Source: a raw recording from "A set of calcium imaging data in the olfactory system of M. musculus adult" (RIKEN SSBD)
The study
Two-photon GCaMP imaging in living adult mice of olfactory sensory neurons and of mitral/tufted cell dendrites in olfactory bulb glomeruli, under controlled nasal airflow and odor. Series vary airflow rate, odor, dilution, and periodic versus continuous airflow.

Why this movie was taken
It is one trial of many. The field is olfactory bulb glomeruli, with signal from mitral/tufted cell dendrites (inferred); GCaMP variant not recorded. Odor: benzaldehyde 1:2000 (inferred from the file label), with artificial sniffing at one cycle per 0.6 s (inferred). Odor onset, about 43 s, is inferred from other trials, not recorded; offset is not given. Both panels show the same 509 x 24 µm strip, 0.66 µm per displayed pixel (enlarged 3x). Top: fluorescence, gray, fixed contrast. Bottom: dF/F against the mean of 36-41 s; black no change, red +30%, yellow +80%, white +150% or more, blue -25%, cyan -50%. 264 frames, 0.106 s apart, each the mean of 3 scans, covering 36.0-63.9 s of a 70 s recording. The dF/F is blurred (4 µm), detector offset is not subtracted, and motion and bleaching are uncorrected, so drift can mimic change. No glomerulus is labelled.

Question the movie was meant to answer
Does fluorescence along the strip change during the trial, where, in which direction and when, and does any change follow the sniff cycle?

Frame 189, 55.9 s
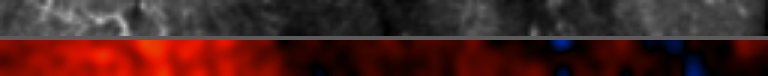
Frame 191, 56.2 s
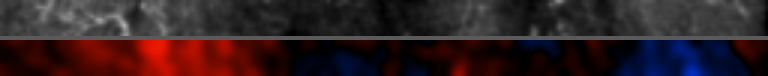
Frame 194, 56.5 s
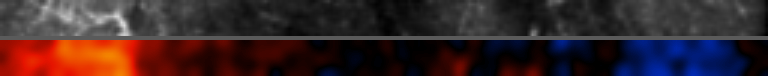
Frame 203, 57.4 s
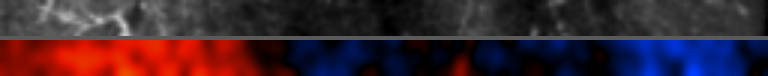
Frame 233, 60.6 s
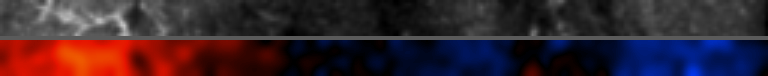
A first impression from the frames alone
Neighbouring tufts alternate half a sniff apart after odor, although the adjoining tuft was early in the sniff during odor. Seen: branched peaks near 55.9, 56.5 and 57.1 s; adjoining rises near 56.8 and 57.4 s and peaks at 58.0, 58.6 and 59.2 s, about 0.3 s later than its neighbour. During odor the adjoining tuft peaked close to the airflow grid and ahead of the other responders. Inference: residual odor may desorb and build up in the nasal air during the pause, while each airflow pulse washes it out; this would flip the phase without any circuit. Reciprocal inhibition from the rebounding tuft is the rival.

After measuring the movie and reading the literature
A glomerulus changes sniff phase after odor ends
In one trial in one mouse, a smell-processing unit that pulsed early in every artificial sniff during an odor pulsed about half a sniff out of step with its immediate neighbour for seven cycles after the odor; why is untested.

The cause of this effect is untested, and the tests that could have tied it to the branched neighbour came out negative. With only one trial, one pair of tufts and no other movie, repeatability is also unknown.

What is seen is firm within this trial. The branched tuft follows the 0.6 s airflow cycle before odor, falls to about 64% of baseline and loses its modulation during odor, then rebounds at nearly its old phase. The adjoining tuft is hardly modulated before odor and pulses early during it (18 of 18 peaks at 0.58-0.02 s). After odor it decays to about 1.2-1.3 times baseline, rises again to 2.0 near 59.2 s and fades by about 61.6 s. In 7 of 7 cycles on this second signal it peaks at 0.35-0.43 s against 0.09-0.11 s for branched; three other tufts show this in 0 of 7. The phase steps across the border within about 3 µm and 8 of 8 subregions agree. The first cycle after offset cannot be read against the decay, and the phase drifts later as the signal dies.

Could the movie's processing make it? Averaging three scans gives about 5.7 frames per sniff, enough for a half-cycle shift though not for fine latency. The dF/F panel and its blur were not used. Gamma and detrending do not matter. The excerpt ends at 63.9 s, after the effect. Lateral motion is small; weak sniff-locked sharpness changes mean axial motion is unlikely but not excluded.

I narrowly favour airflow-locked inhibition acting on slow post-odor excitation (about 40%, inferred), but the branched tuft as the inhibitor only about 15%: dip size ignores branched burst size, residual covariation is not significant, and the slow envelopes rise together. Pause-phase action of residual odor or a metabolite (about 33%) fits the timing and the common rise in both tufts, but plain clearance does not predict a second rise in one responder and not in the other two. Concentration-dependent latency or a cell-type switch remains (about 15%).

The nearest paper opened reports delayed, out-of-phase responses to parent odorants in metabolite-sensitive glomeruli during odor (PMC13684750). Opposed phases between cell types and post-odor rebound are also known. What is left is the change of phase in one glomerulus across odor offset, which I did not find in print; the probable source paper could not be opened and may plot it.

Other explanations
1. Residual odor, or a nasal metabolite, acts in the airflow pause and is washed out by airflow (first reader's idea), about 33%. For: deconvolved adjoining activity peaks at 0.27-0.31 s, away from branched at 0.57-0.01 s; delayed, out-of-phase metabolite responses are reported. Against: plain clearance should fall steadily, but the signal drops to about 1.2-1.3 then climbs to 2.0 at 59.2 s; 0 of 2 other strong responders (mid, far) show this second rise or the flip. The preprint calls metabolite drive poorly modulated. A receptor-specific agent or recovery from adaptation could rescue it.
2. Long-latency excitation at low concentration, or a switch from tufted-like to mitral-like timing in one mixed tuft, about 15%. For: tufted and mitral cells oppose in phase; the late drift toward 0.44-0.5 s would fit falling concentration. Against: the needed delay is about 0.37 s and no intermediate phases were resolved.
3. Motion, focus, bleed-through, saturation or sampling, about 5%. Against: 3-µm phase step, 8 of 8 subregions agree, motion at most 0.07 px, post-odor saturation zero. For: the weak sharpness modulation.
4. Something else, or peculiar to this trial, about 7%.

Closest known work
Nearest opened: PMC13684750 (preprint). Same: mitral/tufted glomerular signals to ester, aldehyde and alcohol derivatives are delayed and appear out of phase with acid responses. Differs: compares odorants during presentation. Left as new: the same glomerulus going from early phase during odor to late phase after it.
PMC7378796 (opened): tufted and mitral cells depolarize in opposite sniff phases. Differs: cell types, not one glomerulus over time.
PMC12236928 (opened; preprint): early glomeruli suppress later ones for over 180 ms. Differs: during odor.
PMC3578271 (opened): juxtaglomerular offset responses and rebound. Differs: no phase reversal in passages read.
PMC6597857 (opened): artificial inhalation; inhalation-linked suppression in 9% of mitral and 2% of superficial tufted cell-odor pairs. Differs: not post-odor; its rarity is mildly against inhibition.
PMC6397952 (opened): concentration-decrement responses. PMC3610170 (opened): offset responses from sniff bursts. Neither describes a flip in the passages read.
Iwata 2017: could not be opened.

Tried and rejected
- Lateral motion: too small. Sharpness as a focus proxy: weak modulation, not a full exclusion.
- Saturation: none after odor.
- Optical mixing: contradicted by the sharp step.
- Indicator lag: linear deconvolution keeps about 0.3 s between the tufts.
- Detrending, window, subregion and gamma choices: phase unchanged.
- Other fit periods: 0.40-0.50 s and 0.80-0.90 s give no signal.
- Branched bursts as driver of the dips: came out negative or not significant, with few cycles and low power. An initial residual r = -0.39 is not evidence after the shift test.
- Slow reciprocal inhibition: envelopes covary positively.

